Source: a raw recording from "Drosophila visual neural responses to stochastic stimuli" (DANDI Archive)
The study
The authors manipulated ion channel expression in single neuron types of the fly motion-detection circuit, to ask how the timing of excitatory and inhibitory inputs to the direction-selective T4 and T5 cells relates to their speed tuning.

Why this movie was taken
It is one of many recordings collected to measure visual responses of individual cell types with altered channels; this excerpt was not chosen for any event. It shows the optic lobe of a living female Drosophila with RNAi against the sodium channel para in Mi1, a medulla neuron that excites T4. Mi1 carries GCaMP6f, brighter as calcium rises; two-photon imaging, 930 nm excitation. One fluorescence panel; no structure is labelled. The session used visual stimuli, but what was shown during this clip, and when, is not stored. Stripes or uniform flicker are probably stray stimulus light. The clip lasts 59.69 s (195 frames, about 0.31 s apart), each averaging 4 raw frames (725-1504 of 11577), so faster changes are blurred. Times assume 13 Hz; a series header says 3 Hz, taken to be an error. Frames appear already motion-corrected (possible black margins and jumps), with 1 px smoothing, fixed contrast and 2x enlargement. No bleaching correction by the movie makers; scale not recorded; view may be rotated or mirrored.

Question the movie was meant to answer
How does calcium in Mi1 neurons with para RNAi behave over time during a visual stimulation session, and does it differ between parts of the field?

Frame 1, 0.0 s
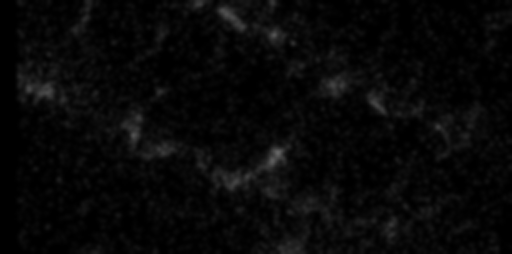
Mi1 neurons are at low, patchy GCaMP6f signal here, probably near resting calcium, although one frame cannot separate calcium from indicator level or how much of each arbor lies in the focal plane. Each medulla column, which serves one point in visual space, holds one Mi1 cell with arbors stacked in several layers along a thin neurite: dendrites in M1 and M5 [PMC7655108] and an output in M9/10. From other work, L1 releases less glutamate when light increases, and Mi1 calcium then rises; chloride channels gated by glutamate (GluClα) and GABA (Rdl) share the sign inversion, and Mi1 tolerates losing its own GluClα [PMC6845231]. Mi1 releases acetylcholine onto T4 dendrites in M10. Para is the fly's voltage-gated sodium channel, and although Mi1 probably signals largely by graded voltage, para could amplify or sharpen its responses. Its knockdown tests whether that current shapes the timing of T4's excitatory input.

The signal comes from small clumps joined into broken, curving rows, probably arbors of neighbouring columns within a medulla layer, while short straight segments nearby look like connecting neurites. The dark territory between rows probably holds layers where Mi1 branches little, together with unlabelled cells. Since columns view different points in space, a local stimulus should raise calcium in some clumps before others, whereas a full-field flash should engage them together.

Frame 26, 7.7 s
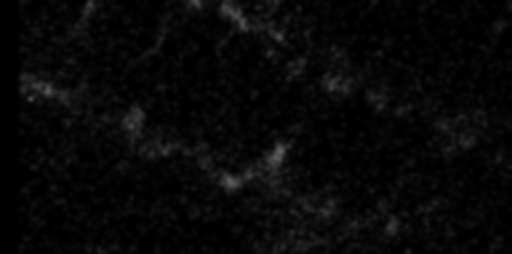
Calcium sweeps along the Mi1 population from the near end of both rows to the far end in about a second, then clears. At 3.7 s GCaMP6f jumps in the forked arbor, its neighbouring segment and the opposite row's near-end segment. The curved arbor peaks at 4.0 s, the clumps beyond it at 4.3 s, and the farthest clump at 4.6 s, when the forked arbor is already back near its starting level. The opposite row keeps step: its middle arbors and short segment brighten at 4.3 s and its far cluster peaks at 4.6 s. By 7.7 s both rows are dim again.

A bright edge or bar crossing successive columns' points in space would produce this order, though the stimulus is unknown. Segments that respond together in the two rows may be arbors of the same cells in two layers, since thin neurites run between the rows. The near-end clump barely joins; it had brightened alone at 0.6 s, so its column was probably driven separately.

Mi1 can therefore still produce large, brief calcium signals under para RNAi, as graded depolarization opening calcium channels would allow, but knockdown strength is unknown and there is no control here.

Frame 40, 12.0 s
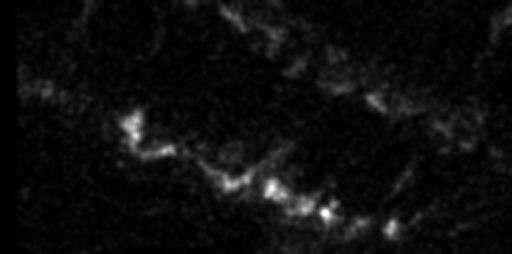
A larger, slower calcium response now builds in the Mi1 arbors of one row in two steps. After little change until 9.2 s, the forked arbor, its neighbouring segment, the curved arbor, the small clumps beyond it and the farthest clump all gain together by 10.2 s, and most ease slightly by 10.8 s. From 11.1 s the clumps and the curved arbor climb steeply, the farthest clump follows through 11.4 s, and the forked arbor jumps only at 11.7 s. Shared onset suggests that these columns were driven by the same brightening, with the second increase reaching the near columns a fraction of a second later; unequal sensitivity could also stagger it.

The opposite row gains only modestly, although it responded clearly in the sweep near 4 s, so its weaker share here is unlikely to reflect indicator load alone. Its layer may carry a smaller signal for slow or prolonged drive. The near-end clump does not join in.

The curved arbor's upright limb fades as clumps brighten beside it, and thin neurites emerge between the rows. A shift in depth could contribute, but would not easily explain the rise in the forked arbor, which keeps its shape.

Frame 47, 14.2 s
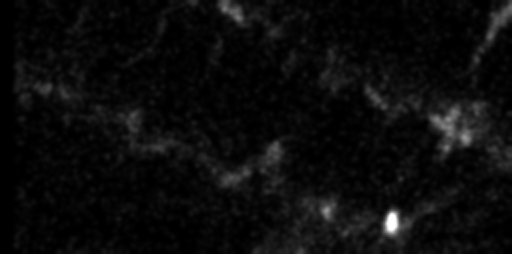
Calcium falls in the Mi1 row that had just responded, but its arbors do not clear together. The clumps beyond the curved arbor weaken first. The curved arbor climbs to its peak at 12.9 s, when they are already dimmer, and fades only by 14.2 s. The forked arbor drops sharply between 12.9 and 13.5 s while keeping its shape, as expected when depolarization ends, calcium channels close, and pumps and exchangers clear calcium.

Other arbors then flare separately: the opposite row's near-end segment peaks at 13.2 s, then the farthest clump and the opposite row's far cluster flare at 14.2 s. This looks more like columns driven at different moments than a full-field flash, though the stimulus is unknown.

The curved arbor's upright limb brightens again as the clumps beside it fade, reversing the earlier exchange. A small shift in depth could do this, but so could opposite calcium changes in two neighbouring processes. A distant neurite brightens together with the far cluster that it meets, so calcium probably fills it.

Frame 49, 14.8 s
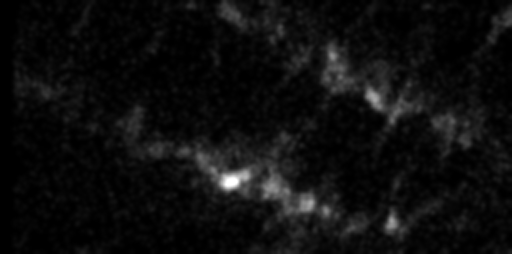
Calcium now sweeps through the Mi1 population from the far end of both rows toward the near end, in about 0.6 s so far, opposite to the sweep near 4 s. In the lower row, the farthest clump is already bright at 14.2 s. The clumps beyond the curved arbor light up at 14.5 s, and the curved arbor flares at 14.8 s as they and the farthest clump dim. The opposite row steps in parallel: its far cluster first, then a short neighbouring segment at 14.5 s, then the next arbor inward at 14.8 s. The forked arbor has not joined in.

Matching order in two rows fits a bright edge or bar crossing neighbouring columns' points in space, now in the other direction, each column's layered arbors rising together; the stimulus remains a guess. T4 would read such sequential input, and needs the order of its inputs to tell the two directions apart. The flares I called separate at the far end at 14.2 s were therefore probably this sweep's start. The upright limb fades again while its neighbours are active, but a shift in depth would poorly explain an ordered advance along two rows.

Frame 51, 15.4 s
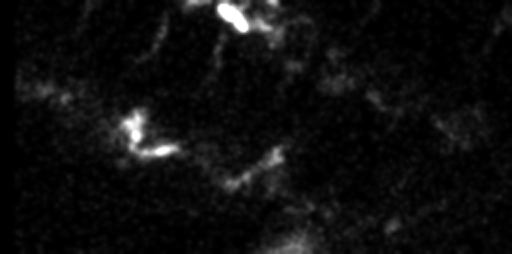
The calcium sweep reaches the near part of both Mi1 rows and shuts off behind. At 15.1 s the forked arbor and its neighbouring segment rise steeply while the curved arbor is still bright. By 15.4 s they are brighter still and the curved arbor has dimmed. The opposite row keeps step: its near-end segment climbs from faint to saturating as its far arbors fade. The near-end clump, which brightened alone at 0.6 s, gains only slightly, so its column may see a different part of the stimulus or be poorly placed in the focal plane.

This continued order strengthens the case for a bright edge or bar crossing successive columns' points in space. Thin neurites now appear between the opposite row's near end and the forked arbor, brightening together with that near-end segment. This supports the idea that these are layers of the same cells, with calcium filling the neurites too. A diffuse patch beyond the lower row brightens at the same moment, so it may be an out-of-focus arbor driven with the near columns. The upright limb has brightened just as its neighbours switch off; a shift in depth or a delayed signal of its own could do this.

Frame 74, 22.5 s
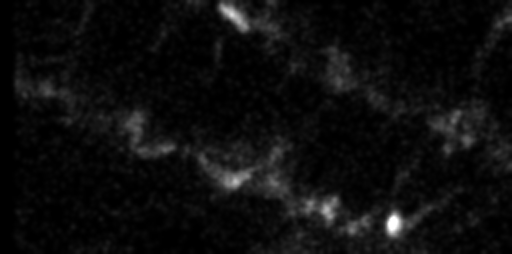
The Mi1 population returns to low calcium after the sweep, then responds again in scattered arbors. By 16.6 s, the forked arbor, its neighbouring segment and the opposite row's near-end segment have lost most of their signal, fitting a brief input followed by rapid calcium extrusion. Clearance has two exceptions. The curved arbor's upright limb peaks at 15.7 s, after its neighbours have shut off, and stays raised past 17 s. The farthest clump and the opposite row's short segment brighten briefly again at 16.0 s, perhaps a second, weaker drive to the far columns.

The near arbors then stay dim, but the farthest clump gains gradually to a small peak at 19.7 s and the curved arbor's base at 20.3 to 20.6 s, so drive is not absent. At 21.2 s the base flares while the forked arbor stays weak. From 21.8 s the farthest clump saturates, the clumps beside it brighten and the opposite row's near-end segment partly recovers, while the base dims without returning to rest. This order does not repeat the earlier sweep. A neurite leaving the farthest clump brightens with its flare, as calcium filling the process would do. Intermittent large responses show that these para-RNAi neurons remain excitable.

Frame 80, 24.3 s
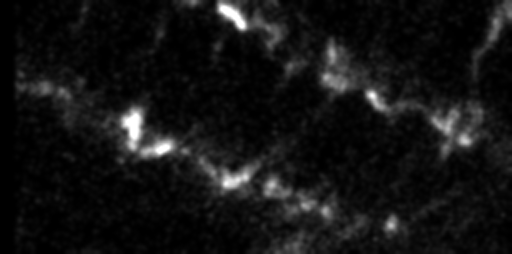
Calcium now rises in many Mi1 arbors almost together, rather than sweeping along the rows over most of a second. After a partial rise from 22.8 to 23.4 s, in which the curved and forked arbors and the near-end clump gain, the forked arbor, its neighbouring segment, the curved arbor and the clumps beyond it all brighten sharply between 23.7 and 24.0 s. By 24.3 s the forked arbor saturates while those clumps already ease. This fits a brightening that reaches many columns nearly at once, though the stimulus is unknown.

The farthest clump behaves oppositely: it stays saturated until 23.7 s, then dims sharply by 24.3 s, as if its column lost its bright input when the others gained theirs. The near-end clump is modestly raised from 22.8 to 24.0 s, so it is not unresponsive.

Most of the opposite row follows about one frame later, its near-end segment saturating at 24.3 s. If these are layers of the same cells, their arbors did not rise strictly together, which weakens my earlier pairing. Neurites there brighten with the arbors they meet, so calcium probably fills them as well.

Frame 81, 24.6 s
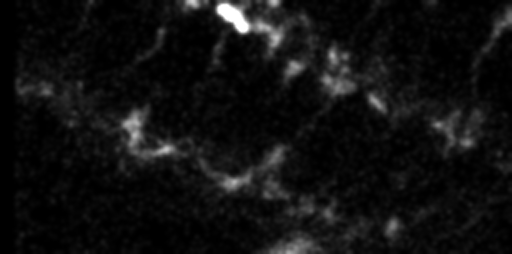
Calcium falls quickly in the lower Mi1 row while the near end of the opposite row stays high. Within one frame the forked arbor and its neighbouring segment drop from saturation to moderate signal, and the curved arbor and the clumps beyond it also weaken. If the brightening ended, calcium channels would close as Mi1 repolarized, and extrusion plus GCaMP6f's fast decay could produce much of this fall.

In the opposite row, the near-end segment saturates more widely and the arbors just beyond it gain signal, while the short segment and far cluster dim. Its activity thus shifts toward the near end, possibly because those columns are driven later.

Fine branches around the forked arbor, the neurites between the rows and the diffuse patch beyond the lower row brighten with the near-end segment, as they did at 15.4 s. They probably carry calcium from the same response, rather than appearing only because focus moved. The upright limb starts to return as its neighbours switch off, again as in the earlier sweep; a repeated shift in depth remains possible.

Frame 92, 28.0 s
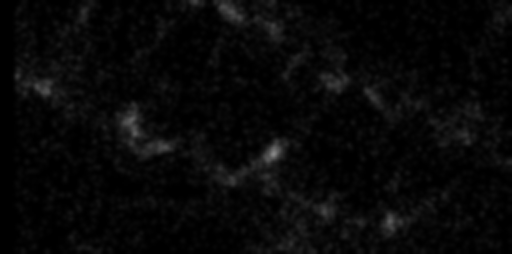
The Mi1 population clears calcium and settles into a quiet period. The opposite row, which had stayed high, collapses between 24.6 and 25.2 s: its near-end segment falls from saturation to a modest signal, and the arbors along the row dim together. Such a broad, quick fall fits the end of excitatory drive, with calcium entry stopping while extrusion continues. The forked arbor drops further too, staying at its lowest level from about 25.2 to 26.5 s.

The curved arbor's upright limb is an exception, peaking at 24.9 s, just after its neighbours shut off, and fading over the next second. A thin neurite runs from it toward an arbor in the opposite row that is dimming, so if they belong to one cell, its layers did not change together. The tissue does slip sideways at 25.2 to 25.8 s, blurring some frames, but the limb had already peaked, so this slip did not cause its rise.

From 26.8 s the forked arbor partly recovers, most at 27.1 s, while most of the opposite row stays dim. This could be weak local input, and is far smaller than the earlier responses.

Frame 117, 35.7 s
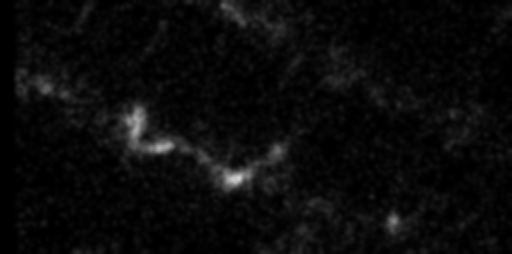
Mi1 calcium turns local, pulsing in a few lower-row columns rather than sweeping. The near-end clump, the least responsive so far, gives its clearest response yet: it rises by 29.2 s, peaks around 30.2 to 30.5 s and has largely cleared by 33.2 s, apart from a small rebound. Its weak share of earlier events therefore reflected weak drive or focus, not an inability to respond.

The forked arbor and its neighbouring segment fire a series of pulses, peaking at 29.8 s, 31.1 to 31.4 s and, largest, 35.1 s, and sinking to a low level at 32.6 s in between. The farthest clump has its own small peak at 32.6 s. The curved arbor's base stays low through 32.0 s, is modestly raised around 33.2 to 33.8 s, then flares at 35.4 s. Different columns are probably receiving light increases at different times, each clearing within a second or so.

The opposite row barely changes, so it no longer keeps step, weakening my pairing of the rows as layers of the same cells, or showing that one layer responds little to this kind of drive. A thin link joins the forked and curved arbors as they brighten, probably filled by calcium.

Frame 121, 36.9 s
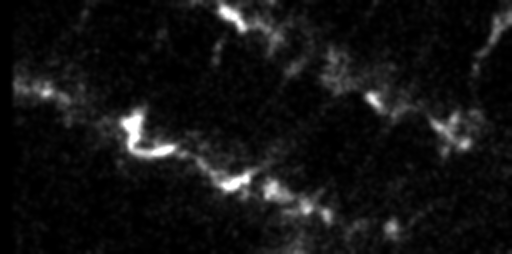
Calcium again moves along both Mi1 rows from the near end toward the far end, the direction of the sweep near 4 s and opposite to that at 14.2 to 15.4 s. After the curved arbor's base dims through 36.3 s, the opposite row's near-end segment begins to rise, then saturates at 36.6 s as the arbors next to it and the near-end clump brighten. By 36.9 s the opposite row's short segment and far cluster have risen, along with the clumps beyond the curved arbor, while the near-end segment and the arbors beside it ease.

A bright edge crossing the columns' points in space in that direction would produce this order, though the stimulus is unknown. The forked arbor was already raised beforehand, and both it and the curved arbor are strongest at 36.9 s, so their place in the order is less clear. The rows keep step again, which partly restores their pairing as layers of the same cells.

The upright limb fades as the neighbouring clumps brighten, the same exchange as before. It recurs with responses whichever way they travel, so it may be linked to the response itself; a shift in depth is not excluded but would not explain the order across both rows.

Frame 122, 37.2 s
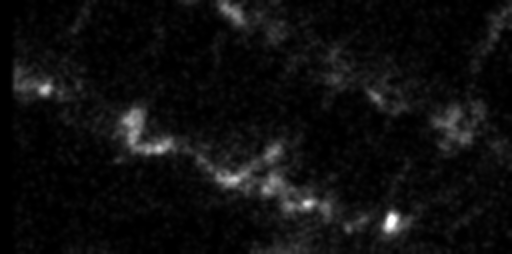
The near-to-far sweep reaches the far end of the lower Mi1 row as calcium collapses behind it. Within one frame, the forked arbor, its neighbouring segment and the curved arbor's base fall from saturation to moderate signal with their shapes largely kept, fitting repolarization that closes calcium channels while extrusion continues. The farthest clump instead climbs from modest signal to saturation, the place expected last if a bright edge crossed the columns' points in space from the near end; it was also last at 4.6 s.

The opposite row dims along most of its length, including its near-end and short segments. Its far cluster has passed its peak while the farthest clump is at its own, whereas the two peaked together at 4.6 s. A lead of one frame, about 0.3 s, is too little to reject their pairing as layers of the same cells.

The upright limb starts to return as its neighbours weaken, and for a moment coexists with them, so their exchange is not strict. The far cluster also looks blurred, and slight movement may add to its fading. The near-end clump stays moderately bright, so clearance is uneven.

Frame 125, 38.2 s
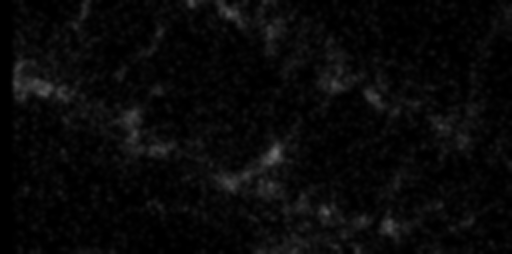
The Mi1 population clears its calcium after the near-to-far sweep, with no new wave following. The farthest clump, the last to respond, falls from saturation at 37.2 s to a faint spot by 38.2 s, most steeply at first. A decay over roughly a second fits brief input, closure of calcium channels and extrusion, with GCaMP6f's own decay limiting how fast the fall can appear. The forked arbor and the clumps beyond the curved arbor lose most of their remaining signal by 37.8 s, and the opposite row fades more gently to a low level.

Clearance is not simply in sweep order. The near-end clump, among the first to rise, stays bright through 37.5 s and only then dims and spreads, so its column may have received longer or renewed drive. The curved arbor's upright limb peaks at 37.5 s, after its neighbours, and outlasts them. It did the same at 15.7 and 24.9 s, so this delayed brightening belongs to the response cycle: either calcium in a process with delayed or opposite responses, or tissue movement that follows each event.

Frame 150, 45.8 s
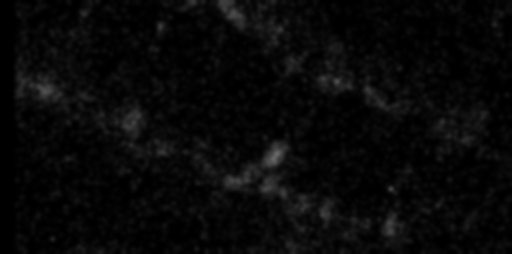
The Mi1 population stays near resting calcium for several seconds, then carries another brief sweep from the near end of both rows to the far end. Both rows are dim through 42.5 s apart from small flickers. At 42.8 s the forked arbor, its neighbouring segment and the opposite row's near-end segment jump. The curved arbor's base peaks at 43.1 s, the clumps beyond it at 43.4 s, and the farthest clump, the short segment and the far cluster at 43.7 s, by which time the forked arbor is already dim. Most of the rise is gone by 44.6 s, fitting short depolarization passed from column to column, then rapid extrusion. The near-end clump stays out, and is at its dimmest at 43.4 s.

This repeats the order and pace of the sweep at 3.7 to 4.6 s, so a bright edge or bar probably crossed the same columns' points in space again. The two rows advance together, which supports pairing them as layers of the same cells.

The upright limb is weak while its neighbours respond and peaks at 44.0 s, after them. That delay recurs with each sweep in either direction, so it is probably tied to the response rather than random drift.

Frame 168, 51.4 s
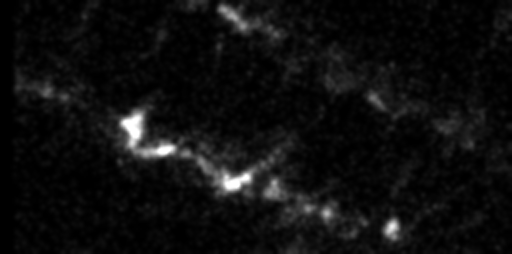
Mi1 neurons of the lower row leave a quiet period of about four seconds with a strong, almost row-wide calcium rise. Most arbors stay dim through 48.6 s. The curved arbor's base leads, roughly doubling at 48.9 s and holding a modest gain until 50.5 s. The forked arbor joins from 50.8 s, and by 51.4 s it, its neighbouring segment and the base saturate. The farthest clump doubles within the last frame and the clumps between gain moderately, while the near-end clump does not join. Many columns have probably just received a light increase, depolarizing Mi1 and opening calcium channels. The forked arbor and farthest clump jump in the same frame, so this is not an ordered sweep from either end.

The opposite row gains only weakly, mainly in its near-end and short segments, as it did near 12 s. If it holds layers of the same cells, those layers share in sweeps but carry little of this slower response.

The link between the forked and curved arbors shows by 49.5 s, before the large rise, and the upright limb thins. A shift in depth alone poorly explains such a jump in arbors that largely keep their outlines.

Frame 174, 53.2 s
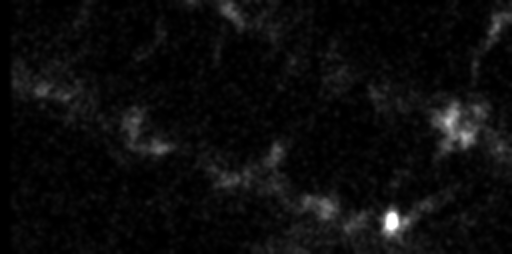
Mi1 neurons of the lower row end their shared response, and a new one starts at the far end. The forked arbor, its neighbouring segment and the curved arbor's base stay near saturation until 52.0 s, then fall most steeply between 52.0 and 52.6 s and are faint by 53.2 s. This fits depolarization held for under a second, then repolarization with calcium extrusion. The opposite row follows only partly: its near-end segment is bright at 52.0 to 52.3 s, later than the forked arbor, when the near-end clump also gains modestly. The near-end columns were probably driven last.

Between 52.9 and 53.2 s, the farthest clump and the opposite row's far cluster flare together while nearly everything else stays dim. That matches the start of the far-to-near sweep at 14.2 s, and supports the pairing of these two as layers of the same cells. A bright edge may be entering at their points in space. A neurite meeting the far cluster brightens with it, as then, probably because the same calcium response fills it.

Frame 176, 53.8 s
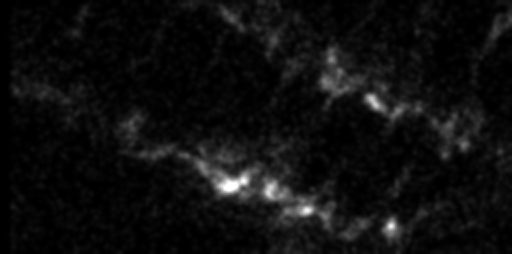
The Mi1 population repeats its far-to-near sweep, with calcium again stepping from the far end of both rows toward the near end. The farthest clump and far cluster led at 53.2 s. By 53.5 s the opposite row's short segment flares with the clumps beyond the curved arbor, and by 53.8 s the curved arbor's base saturates as the next arbor inward in the opposite row brightens. Behind this front, the farthest clump and far cluster dim, fitting brief depolarization and extrusion. The forked arbor has not joined in.

Order and pace closely match 14.2 to 14.8 s, so a bright edge or bar probably crossed these columns' points in space again at similar speed. This supports reading the 53.2 s flares as a sweep's start, and strengthens the pairing of the rows as layers of the same cells.

The upright limb is weak while the neighbouring clumps are active, as in every sweep so far. Whatever its cause, a shift in depth poorly explains the same ordered progression in both rows.

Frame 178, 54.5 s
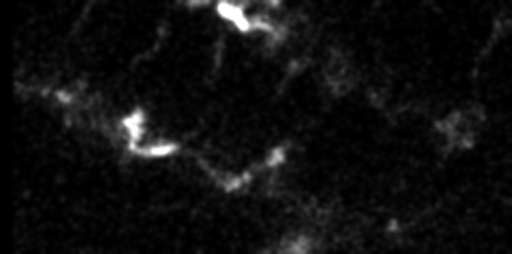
The Mi1 population completes its second far-to-near sweep, as calcium reaches the near columns and falls behind them. At 54.2 s the forked arbor, its neighbouring segment and the opposite row's near-end segment rise while the curved arbor's base is still bright. By 54.5 s all three saturate, the base and the clumps beyond it have faded, and the near-end clump gains only slightly.

This closely repeats 15.1 to 15.4 s, about 39 s earlier. The near-to-far sweep at 42.8 to 43.7 s likewise follows its counterpart at 3.7 to 4.6 s by 39.1 s, and the row-wide rise at 51.4 s follows that near 12.0 s, so the stimulus sequence probably looped. Para-RNAi Mi1 cells thus respond reproducibly, without obvious fatigue, though the brightest arbors reach the display ceiling and modest changes there would be hidden.

The upright limb, the neurites between the rows and the diffuse patch also return at the same phase, so what I called drift is not random. The neurites and patch brighten with the near-end segment and probably carry its calcium. The limb's brightening as its neighbours shut off could be a process with delayed or opposite responses, or movement in depth locked to the stimulus.

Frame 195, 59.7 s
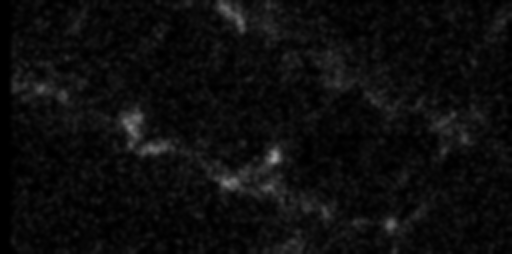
Mi1 neurons clear their calcium after the second far-to-near sweep, but first the far columns respond once more. The farthest clump more than doubles at 54.8 s and the opposite row's short segment peaks at 55.1 s, with smaller gains in the far cluster and the clumps beyond the curved arbor. A weaker far-end rise followed the earlier sweep at 16.0 s, so this is probably a second drive to those columns. By 55.4 s the forked arbor, its neighbouring segment and the opposite row's near-end segment have collapsed from saturation, as expected when depolarization ends and extrusion continues, and the limb, diffuse patch and neurites fade.

The arbors then only fluctuate weakly until a slight gain at 59.7 s. The forked arbor stays somewhat brighter than in the matching quiet at 16.6 to 20.0 s. A rising background, probably stray light, explains part of this. The quiet broadly fits a looped stimulus.

Across the minute, para-RNAi Mi1 cells gave brief, repeatable responses that differed in timing and size between columns, with little sign of fatigue. Without a control or stimulus record, and with averaging blurring fast kinetics, para's contribution to Mi1 timing cannot be judged here.

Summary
Mi1 neurons carry light-increase signals, column by column, to T4. From other work, light reduces L1's glutamate release, and Mi1 calcium rises through a sign inversion shared by glutamate- and GABA-gated chloride channels [PMC6845231]; Mi1 then excites T4 with acetylcholine. Here Mi1 arbors with para RNAi, in two broken rows, alternated between dim periods and brief calcium rises. Calcium swept from the near to the far end of both rows at 3.7 to 4.6 s. A slower response built in one row from 9.8 s to about 13 s. From 14.2 to 15.4 s calcium swept back, far to near. Scattered responses followed at 21.2 to 22.5 s, and many arbors rose almost together at 24.0 to 24.3 s. Local pulses came at 29 to 36 s in the lower row, then a near-to-far sweep at 36.6 to 37.2 s. A near-to-far sweep at 42.8 to 43.7 s, a row-wide rise at 51.4 s and a far-to-near sweep at 53.2 to 54.5 s each repeated an event about 39 s earlier. A small second rise in the far columns followed at 54.8 to 55.1 s, then the arbors stayed low.

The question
The movie answers partly. Mi1 calcium under para RNAi changes in brief responses, many falling within about a second, separated by dim periods. It clearly differs across the field in three ways. Timing differs: in five sweeps, three near-to-far and two far-to-near, calcium crossed the rows in about 0.6 to 1.2 s in an ordered sequence. Response type differs: the opposite row took part in the sweeps but gained little during the slower responses near 12, 30 to 35 and 51 s, when the lower row rose strongly. Single columns differ too: the near-end clump usually responds weakly and often alone, as at 0.6 and 30 s. Why regions differ remains open, because stimulus, depth of focus and indicator level are unknown. Para's effect cannot be judged without controls.

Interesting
First, sweeps in both directions recurred after about 39 s with the same order and pace. Mi1 cells were probably following a looped sequence of moving stimuli without obvious fatigue, although the brightest arbors reach the display ceiling. I am fairly sure of the recurrence, less of the cause. Aligning stimulus records, or correlating the full recording at that lag, would test it.

Second, the two rows advanced together in all five sweeps, within about a frame, yet the opposite row was nearly silent during the slow responses. They are probably layers of the same cells whose arbors carry fast and slow drive differently; different cells remain possible. Sparse labelling of single Mi1 cells with simultaneous imaging of their layers would decide.

Third, the curved arbor's upright limb dimmed while its neighbours responded and brightened 0.3 to 1 s after the curved arbor's peak, whichever way the sweep ran. No sideways slip of the tissue accompanied these rises; the one clear slip, at 25.2 to 25.8 s, came after the limb had peaked. The limb may be a process with delayed or opposite responses, or the tissue may move in depth with the stimulus. A calcium-insensitive red marker imaged alongside would separate these.

